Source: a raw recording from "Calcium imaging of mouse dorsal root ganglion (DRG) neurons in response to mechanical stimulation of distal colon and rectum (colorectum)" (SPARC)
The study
The authors image mouse dorsal root ganglia (DRG) still connected to the colorectum ex vivo, to characterize how colorectal sensory neurons respond to chemical and mechanical stimuli and where they lie in the ganglia.

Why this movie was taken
It is one of many recordings across ganglia, mice and stimuli, made to find responding neurons; it was not chosen for what it shows. It films the L1 DRG of a female mouse (14.8 weeks, saline group). VGLUT2 sensory neurons express GCaMP6f (VGLUT2-Cre x Ai95D), brighter when calcium rises; only a small share serve the colon. The stimulus, read from the file name, is probably graded distension (15 to 60 mmHg steps); onset times are not recorded. "lyr1" is probably a focal layer. Widefield. Top: fluorescence as deposited, reduced in size. Bottom: same field, aligned, showing each spot's rise over baseline relative to its surroundings (black none, white 4%), lightly smoothed. It hides whole-field changes; focus shifts, movement or debris can light it up, and rings or crescents are probably dust. 175 frames over about 35 s (about 0.2 s apart, timing inferred from this mouse's other recordings); one frame in 12 kept, so brief events can be missed. Scale unknown.

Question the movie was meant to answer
Do any neurons in this ganglion change calcium during the recording, and if so, which and when?

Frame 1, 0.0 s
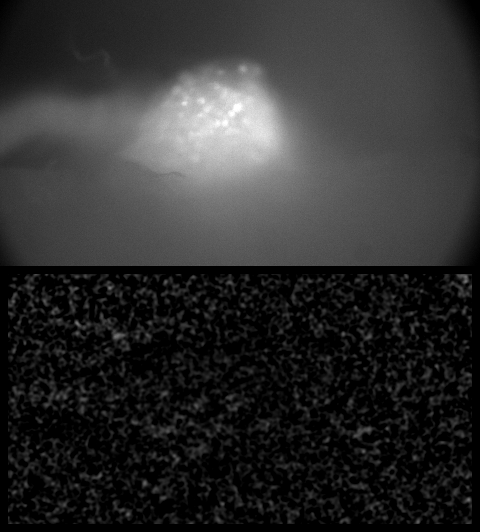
The L1 dorsal root ganglion is at or near rest, with no soma standing out as having raised its calcium. It holds the cell bodies of sensory neurons whose axons split, one branch running to the periphery and the other to the spinal cord. The paler band joining one side is probably a root or the spinal nerve. From other work, colonic afferents reach thoracolumbar ganglia such as L1 mainly through the lumbar splanchnic nerves. Stretch of the gut wall opens mechanosensitive channels in their endings, and spikes travelling toward the cord can also invade the soma, where voltage-gated channels admit calcium that GCaMP6f reports. Most VGLUT2 neurons here serve skin, muscle or other organs, so distension, if that is the stimulus, should recruit only a few scattered cells.

About a dozen or more somata already glow above a diffuse haze from out-of-focus neurons and axons. That brightness alone cannot separate strong GCaMP expression, sharp focus or high resting calcium from firing. The change map shows only noise-level speckle across the ganglion, and its slightly stronger patch lies outside it, near a loose strand. A response should appear as a compact, soma-sized rise within the ganglion, lasting longer than the noise.

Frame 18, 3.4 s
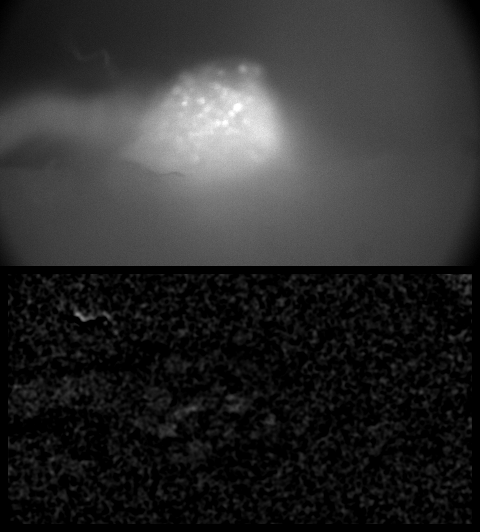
The ganglion's neurons still show no convincing calcium response, so either no effective stimulus has reached them yet or any activity is too weak or too deep to resolve. The bright somata keep essentially the same relative brightness, and the ganglion as a whole stays steady to within a few tenths of a percent until 3.2 s. That fits strong expression or sharp focus better than a new burst of firing, though it cannot exclude steady activity.

Within the ganglion, faint patches on the change map are present from 0.6 s and persist to 3.4 s. One is elongated and another ring-like, just below the brightest cells. They are broad, barely above the noise and hold nearly steady, whereas a neuron starting to spike should fill its soma with a compact rise that has an onset. Tissue position, focus or dust probably explains them, although weak signal from blurred deeper cells remains possible. The strongest change is still the loose strand outside the ganglion, whose outline alters at 3.4 s. That indicates movement rather than neuronal calcium.

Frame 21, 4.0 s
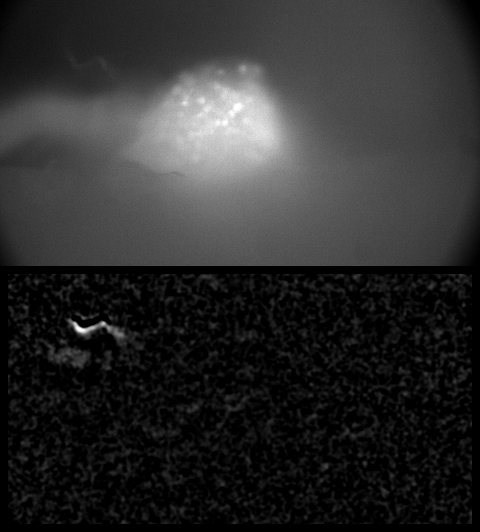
The ganglion itself is disturbed for the first time, while its neurons show no detectable calcium response. Between 3.4 and 4.0 s the whole ganglion dims, by about 1.4% once settled, and the attached root or nerve dims with it, so the faint patches noted earlier sink almost into the noise. A shared, abrupt fall across cell bodies and axon bundle fits a slight pull or tilt out of focus better than separate neurons falling silent. GCaMP6f can dim within a few hundred milliseconds, so brief weak activity in deep cells is not excluded, but no soma ever filled in as a compact rise.

The loose strand swings at the same moment. It lies away from the nerve at 3.6 s and nearer to it by 4.0 s, with darkness where it had been. Calcium rising in a stationary axon would brighten it in place. The strand's blurred tail reaches the nerve's border, so it is probably a tethered wisp of connective tissue or nerve that whips when the tissue is pulled. A first distension step tugging on the attached nerves could do this, as could a change in bath flow.

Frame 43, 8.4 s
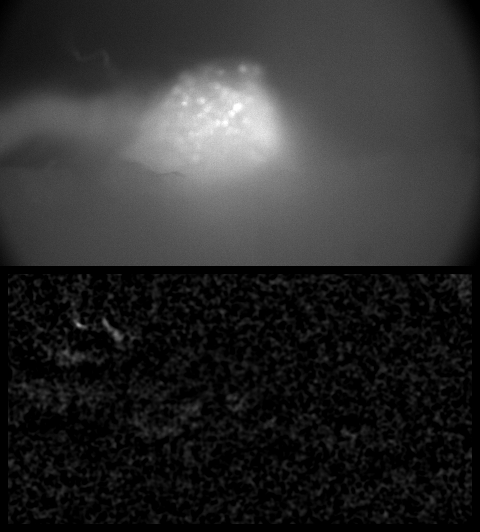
The ganglion is recovering from the disturbance that began near 3.6 s, and its neurons still show no resolvable calcium response. Ganglion and nerve stay dimmest until about 5.5 s, then brighten slowly together, regaining most of the lost signal by 8.4 s. On the change map this appears as a weak haze over the root or nerve from about 6.2 s, and by 7.6 to 8.4 s over the flank nearest that bundle. Volleys in many axons could raise calcium there, but a return to the earlier brightness, shared by bundle and ganglion and without responding somata, better fits tissue settling back toward its first focus. The bright somata keep their relative brightness and none fills in.

The faint ring reappears at the same spot just below the brightest cells from about 6.2 to 7.6 s, as the tissue settles. Its hollow shape and tie to tissue position fit dust or an edge effect better than a spiking soma.

The loose strand shifts by 4.8 s, then roughly holds that position while its signal waxes and wanes.

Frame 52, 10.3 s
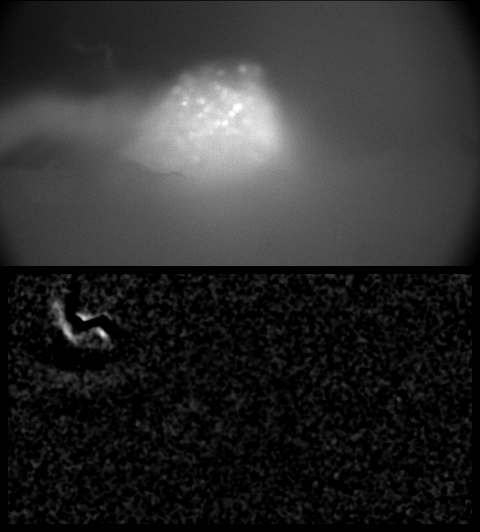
The ganglion completes its recovery and is then disturbed a second time, with no calcium response that can be assigned to a cell. The bright somata hold their relative brightness, and no compact rise fills any of them.

Ganglion and nerve regain nearly all their starting brightness by 8.7 to 8.9 s, about 5 s after the first disturbance began. The haze over nerve and near flank, and the ring just below the brightest cells, are accordingly strongest around 8.9 to 9.1 s. All weaken together between 10.1 and 10.3 s as the whole ganglion begins to dim again. Neurons firing independently would be unlikely to rise and fall in step with an axon bundle and a hollow ring, so these signals follow the tissue's position.

The loose strand fades by 10.1 s and is abruptly displaced by 10.3 s, leaving a dark track edged by bright bands. This onset comes about 6.5 s after the first, and again strand, nerve and ganglion change together, so one pull probably reaches all of them. A second distension step is one candidate, but two events cannot establish it.

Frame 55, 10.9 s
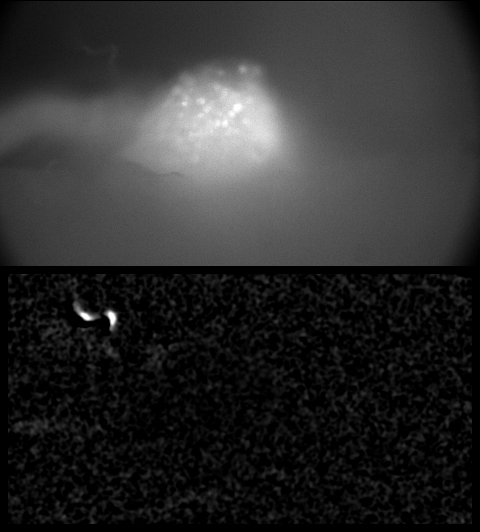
The ganglion is displaced and stays displaced, while its neurons show no detectable calcium response. From 10.3 s the tissue shifts slightly against the optics and the whole ganglion dims, having lost about 1.5% by 10.9 s. No soma shows a compact rise as this happens, so cells in focus are not visibly recruited by whatever is pulling the tissue. Weak or deep activity remains possible.

The loose strand changes most, swinging across its usual position. It lies on the nerve side at 10.5 s, appears on both sides at 10.7 s, and by 10.9 s lies on the far side and nearer the ganglion. The doubled outline probably reflects movement between or during exposures. Calcium spreading along an axon would not carry the whole fibre sideways. Its rapid swing, beside a ganglion that steps and holds, suggests a light tethered strand set in motion by the same sudden tug.

Barely visible patches at 10.7 to 10.9 s lie at the nerve's border and where it meets the ganglion's shoulder. Such tissue edges are where a small displacement should show.

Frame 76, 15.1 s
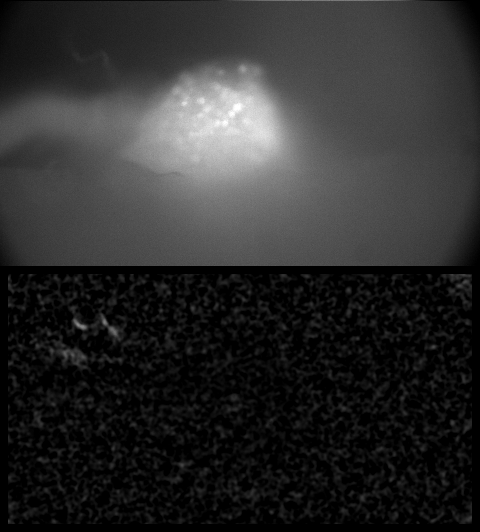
The ganglion remains held in its displaced position for most of this interval, and its neurons show no resolvable calcium response. It stays about 1.8% dimmer than before the second pull, on a flat plateau from about 11.5 s until it starts to recover at 15.1 s. The tissue is therefore under a sustained force for about 5 s rather than drifting. The bright somata keep their relative brightness and none fills in, so sustained firing strong enough to lift soma calcium is unlikely in the cells in focus. Neurons deeper in the ganglion could still be active unseen.

The nerve or root dims with the ganglion. A faint patch along its strand-facing border appears by 12.3 s and is clearest at 15.1 s, while a fainter patch below its opposite border fades after 13.7 s. Axons carrying a volley should brighten along the bundle, whereas here its interior darkens relative to its margins, as a shift or focus change would make it do.

The loose strand is back near its baseline position by 11.7 s, then shows a weak, slowly strengthening outline.

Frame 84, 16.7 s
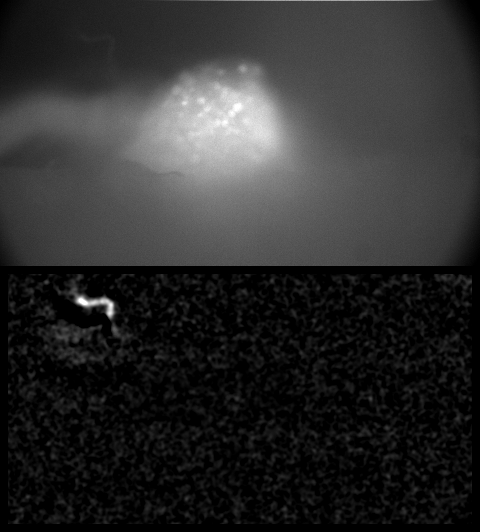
The ganglion is released from its displacement and then pulled a third time, still without a calcium response that can be assigned to a cell. From 15.1 to 15.5 s ganglion and nerve brighten back together, and the haze over nerve and near flank returns with the weak curved patch inside the ganglion. By 16.7 s all have sunk toward the noise as the tissue dims again. No soma fills in, so this in-step rise and fall reflects tissue position rather than firing.

The loose strand had not settled: between 16.3 and 16.7 s it swings away from the nerve, leaving darkness where it lay.

The onsets near 3.8, 10.3 and 16.7 s are about 6.5 s apart, and the two completed episodes each lasted about 5 s. That resembles the published protocol for such preparations, in which 15, 30, 45 and 60 mmHg are applied as 5 s steps (PMC6513768). The pulls are therefore probably distension steps transmitted through the attached nerves, although no pressure trace confirms it. They would mark the stimulus, not a neuronal response.

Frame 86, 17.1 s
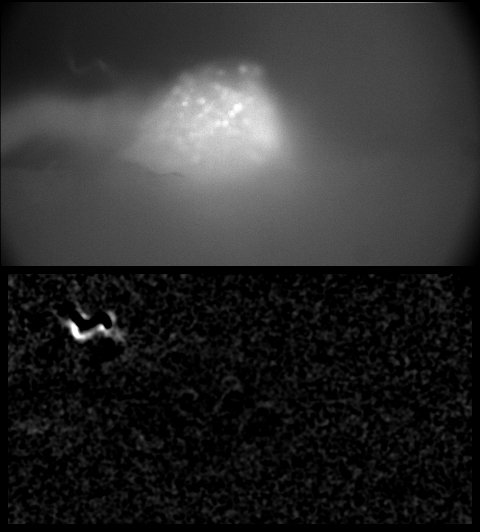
The ganglion is being pulled further than before in the third episode, and its neurons still show no calcium response. By 17.1 s it has shifted by roughly a fifth of a soma's width, about twice the second shift, and is dimming. The bright somata look slightly softer and none fills in. The faint thin arcs that appear beside the brightest cells are hollow, as expected of fixed dust exposed when displaced tissue is brought back into register, not of spiking cell bodies.

The nerve or root loses the patch along its strand-facing border between 16.7 and 17.1 s, while a weak one appears below its opposite border. The bundle dims along its interior, which fits a sideways shift with some loss of focus. A volley in its axons should brighten that interior.

The loose strand swings back from its far position to the nerve side within about 0.4 s, outlined at both places at 16.9 s. The same tug probably moves strand, nerve and ganglion. A larger pull at the third onset would be expected if distending pressure is being raised stepwise, but pressure is not shown.

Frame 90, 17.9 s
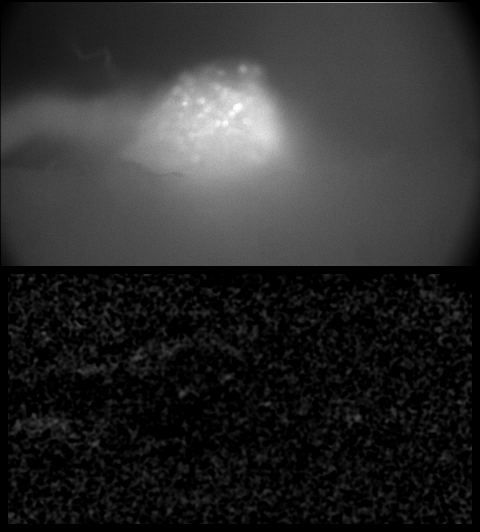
The ganglion stays displaced through 17.9 s, and its neurons remain without a detectable calcium response. Only the loose strand comes to rest. The ganglion keeps dimming slightly and its somata remain a little softer than before the pull, so the force on the tissue has not been released. None of the somata fills in. The thin arcs beside the brightest cells weaken to one speck barely above the noise, too small and weak to call a responding cell.

The loose strand recoils from the nerve side in decreasing steps and matches its baseline position by 17.9 s. A calcium signal in a fixed axon would decay in place, whereas this strand's doubled outline closes up as it returns. A light strand ringing down while the ganglion is held fits a sudden, sustained tug.

The nerve or root keeps its weak patch below the border away from the strand, and by 17.9 s a faint band also runs along its strand-facing border onto the ganglion's shoulder. With both margins lit and the interior dimmed, a small focus change or tilt of nerve and ganglion probably accompanies the shift. An axonal volley remains less likely.

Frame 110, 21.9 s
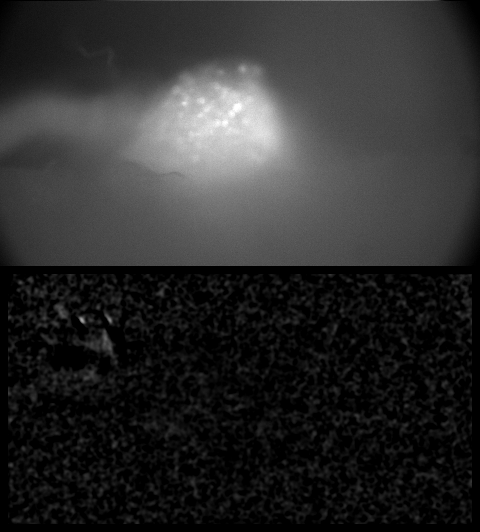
The ganglion is held displaced until 21.5 s and then released, with no calcium response that can be assigned to a cell. It sits about 1.8% below its brightness before the third pull throughout this hold, and the bright somata keep their relative brightness. The speck beside the brightest cells reappears as a thin arc at 18.5, 20.5 and 21.3 s without ever filling a soma, as expected of dust against displaced tissue.

The nerve or root stays lit along both margins until 21.3 s, with its interior dark. Between 21.5 and 21.9 s the ganglion and nerve brighten together, the band at the ganglion's shoulder and the arc disappear, and the loose strand shifts away from the nerve, leaving darkness where it lay. This is the release of the third episode, 5 s after its onset at 16.7 s and 6.6 s after the previous release at 15.1 s. A sustained pull that lets go after 5 s fits a distension step ending better than bath flow. No soma rise accompanies either the hold or the release.

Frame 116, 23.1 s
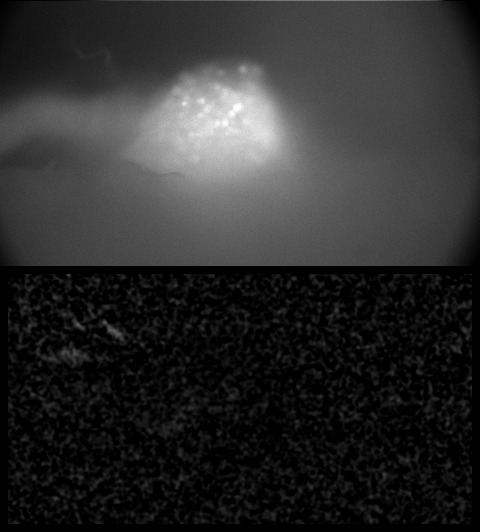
The ganglion rests near its original position between two pulls, and its neurons still show no calcium response that can be assigned to a cell. Ganglion and nerve have regained most of their brightness and hold it until about 22.9 s. The bright somata hold their relative brightness. The small mark just below the brightest cells returns from about 22.3 to 22.9 s and weakens by 23.1 s. It has appeared here in each earlier rest and faded with each pull, so it follows tissue position, as dust or an edge would, although a weak signal cannot be ruled out.

The loose strand stays displaced until 22.3 s, passes close to its baseline position at 22.5 s, then settles slightly to the other side, as a recoiling strand would. A faint haze over the ganglion's lower near flank appears by 22.1 s and weakens by 23.1 s, as in the previous rest. The nerve or root regains the patch at its strand-facing border by 22.9 to 23.1 s. Shared, position-linked changes of this kind still do not point to axonal firing.

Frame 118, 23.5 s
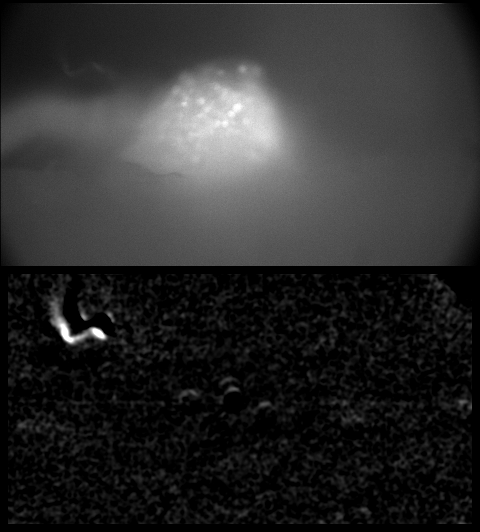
The ganglion is pulled a fourth time, further than before, and its neurons still show no calcium response. Between 23.1 and 23.3 s it shifts by about a third of a soma's width and holds there to 23.5 s while the whole ganglion dims. Several thin arcs appear together in and beside the ganglion, all bowed the same way, one capping a dark disc just below the brightest cells. Dust fixed in the optics would leave such pairs when moving tissue is realigned, whereas firing cells would fill in one by one. The bright somata look only slightly softer.

The loose strand swings toward the nerve, still travelling at 23.5 s while the ganglion's step holds. The nerve's border patch survives at 23.3 s and is lost by 23.5 s.

This onset follows the previous one by 6.6 s, continuing the regular series at 3.8, 10.3 and 16.7 s. The second to fourth shifts grow steadily, roughly as one to two to three. Four pulls of rising size match the published four-pressure sequence (PMC6513768) and make distension the likeliest cause, with this probably the highest pressure. The pressure itself is not recorded here.

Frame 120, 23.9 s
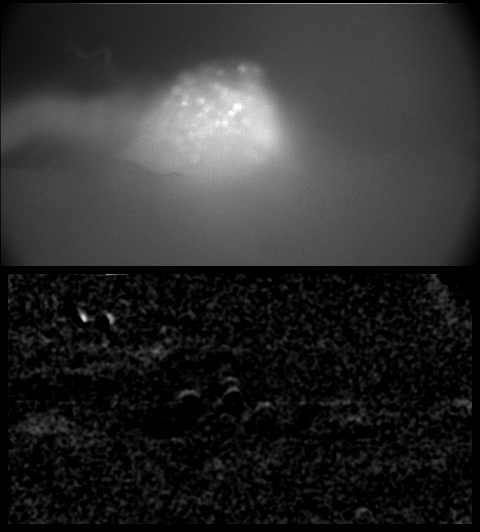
The ganglion is held at its largest displacement while the loose strand recoils, and its neurons still show no calcium response. The bright somata hold their relative brightness, and the thin arcs persist through 23.9 s without filling in, although the dark disc beneath one becomes less distinct. Arcs that hold their place and shape this long fit dust against shifted tissue better than cells whose calcium is rising. If this is the highest distending pressure, neurons in focus are not visibly recruited at its onset.

The strand is outlined at both places at 23.7 s and by 23.9 s lies close to its baseline position, slightly away from the nerve. The nerve or root regains weak patches along both margins, including the junction with the ganglion's shoulder. The patches stand out partly because the ganglion, its near flank and the nerve's interior have all dimmed by about 2% while the surroundings changed less. An axonal volley should brighten the bundle's interior, so tilt or focus loss is likelier, and a broad dimming need not mean that neurons fell silent.

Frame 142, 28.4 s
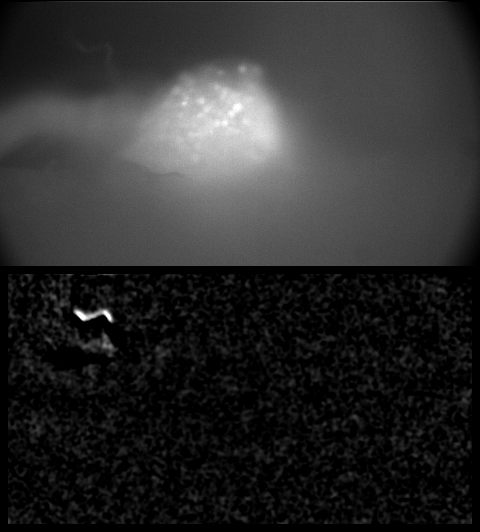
The ganglion is held displaced until about 28.0 s and then released toward its position before the fourth pull, with no calcium response in its neurons. It stays about 2.2% dimmer throughout the hold. The thin arcs keep their place and shape through 28.0 s, weaken at 28.2 s and have vanished together by 28.4 s, as the near flank and the nerve's interior regain brightness. Separate cells would not switch off in unison, so this strongly supports dust against shifted tissue. The bright somata keep their relative brightness and none fills in during about 5 s of what is probably the strongest distension.

The loose strand rests close to its baseline position from 24.7 to 27.6 s, then by 28.4 s lies away from the nerve, leaving darkness where it had been. It moved the same way at the previous release, 6.6 s earlier. A blurred patch between strand and nerve, clear by 26.1 s beside a dark band, survives the ganglion's return. It is probably the strand's defocused tail, which may have contributed to the border patch I earlier assigned to the nerve.

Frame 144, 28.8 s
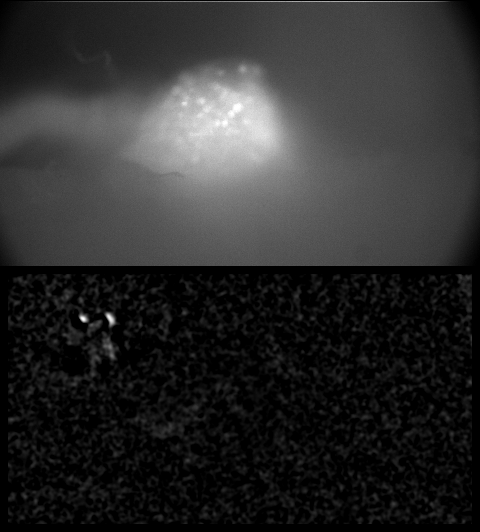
The ganglion has been released and is settling, and its neurons still show no calcium response. Ganglion and nerve regain the brightness of the earlier rests by 28.6 s. The bright somata keep their relative brightness and none fills in. The thin arcs stay absent, as expected with the tissue close to its original position.

The loose strand recoils toward the nerve over about 0.4 s. Its continuous displaced outline at 28.4 s shortens by 28.6 s and is reduced to two bright spots at its bends by 28.8 s, as expected when a bent strand again nearly overlaps its baseline outline. The blurred patch between strand and nerve narrows and weakens over the same interval, which supports reading it as the strand's defocused tail.

A faint haze appears over the ganglion's lower near flank by 28.6 s and persists at 28.8 s. The same haze appeared in every earlier rest and vanished in every pull. It therefore marks the tissue's resting focus rather than firing, though weak activity in blurred deeper neurons is not excluded.

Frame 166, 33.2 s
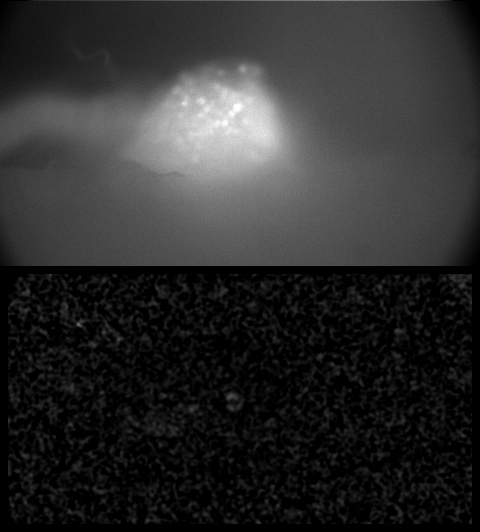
The ganglion stays at rest after the fourth release, and its neurons still show no calcium response that can be assigned to a cell. The bright somata keep their relative brightness and none fills in. A fifth pull would have been due near 29.8 s, but the ganglion keeps its brightness and only the loose strand and its tail shift briefly, settling by about 30.4 s. Four pulls and then quiet fit a four-pressure sequence that has ended better than continuing pulsed bath flow or gut rhythm.

The one compact change is a faint mark just below the brightest cells, near the noise from 29.6 s and a clear small ring by 33.2 s. It is about soma-sized, but its centre stays dark, and it lies about where an arc capped a dark disc during the fourth pull. A mark at this spot was present in every earlier rest and weakened in every pull, so dust seen against slowly settling tissue explains it better than a firing neuron. It is somewhat stronger now, and a weak rise in a cell beneath is not excluded.

The haze over the ganglion's lower near flank persists through 33.2 s, as expected while the tissue rests.

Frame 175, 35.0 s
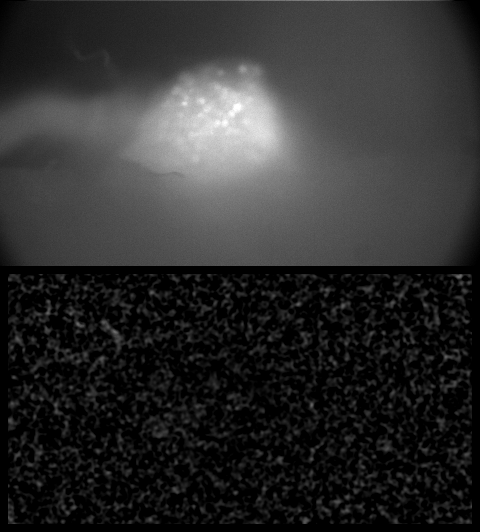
The ganglion's neurons end the recording at rest, without a calcium response that can be assigned to a cell. The bright somata keep their relative brightness to 35.0 s. The ring below the brightest cells looks more like a small spot, brighter on one side, around 33.8 to 34.2 s, weakens by 34.6 s and cannot be picked out at 35.0 s. A soma's calcium could fall this fast, so the fading alone does not exclude a weak response. Its earlier hollow shape and its presence in each rest still favour dust against settling tissue. It was weakest during the four pulls, so it is not a distension response in any case. Stronger speckle across the whole last frame could hide a faint remnant.

The haze over the lower near flank lasts to 34.6 s and is barely visible at 35.0 s. The loose strand begins another small shift from about 34.4 s, its limb nearest the ganglion outlined most clearly at 35.0 s, with no matching change in the ganglion.

If the four pulls were distension steps, the stimulus was delivered between about 3.6 and 28.4 s. Colonic neurons in this ganglion were then too few in focus, too deep, or too weakly or briefly driven to be seen.

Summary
The L1 ganglion houses sensory neurons whose peripheral axons serve skin, muscle and viscera, with only a small share reaching the colon. From other work, stretch of the colon wall opens mechanosensitive channels in afferent endings, and spikes invading the soma admit calcium, which GCaMP6f reports. Over 35 s, a dozen or more somata glowed steadily and none filled in as a convincing calcium rise. What changed was mechanical and regular. The whole ganglion, nerve and a loose tethered strand were disturbed four times, starting near 3.8, 10.3, 16.7 and 23.3 s. Each episode lasted about 5 s, with the first recovering gradually by about 8.9 s and the others letting go at 15.1, 21.7 and 28.4 s. The ganglion dimmed by about 1.4, 1.8, 1.8 and 2.2%, and its shift grew to about a third of a soma's width. Thin arcs appeared during the larger shifts, as expected of dust against displaced tissue. Haze over nerve and near flank, and a small mark below the brightest cells, were strongest while the tissue rested. The mark was clearest at 33.2 to 34.2 s.

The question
The movie answers this partly. No neuron shows a calcium change that can be assigned to it with confidence, and the in-focus somata keep their relative brightness at 0.0, 10.3, 17.9, 23.9 and 35.0 s. A soma rising by 2% for a second while the tissue was steady would have stood out. The brightest cell is too bright on display for its glow alone to reveal a rise, but the change map shows no compact rise there during the pulls. The nearest candidate is the soma-sized mark at 33.2 to 34.2 s. A mark at this spot recurs at each rest and fades in each pull, so dust is likelier. The arcs at 23.9 s are not responses. The four pulls probably mark the stimulus: published preparations of this kind used 5 s steps of 15, 30, 45 and 60 mmHg (PMC6513768). Another distension recording of this ganglion shows a similar series of pulls, and a shear recording at this focal layer does not. If so, neurons in focus did not visibly respond at any pressure. Brief events between kept frames or during the jolts, weak or deep cells, and a rise shared by the whole field could still be missed, so this does not show that the ganglion is insensitive to distension.

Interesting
The neurons differ widely in steady GCaMP brightness. This could reflect reporter expression, depth or resting calcium. The difference is clear, its cause is not. A focal stack followed by calcium-free solution or ionophore calibration would separate these.

The pulls come about 6.5 s apart, grow in displacement, and stop after four, as a rising pressure series transmitted through the attached nerves would. I am sure of the movement and its rhythm, and fairly sure of the cause. Recording colon pressure alongside, or clamping the nerve between colon and ganglion, would test it. The movement may then serve to time the stimulus in recordings without a pressure trace.

The ganglion's largest pull, at 23.3 s, was not followed by a visible soma response, so slight movement may not excite these cell bodies. Confidence is low, because the force is unknown and the cells' viability was not shown here. Controlled displacement of the ganglion, followed by high potassium to confirm that the neurons can respond, would test this.

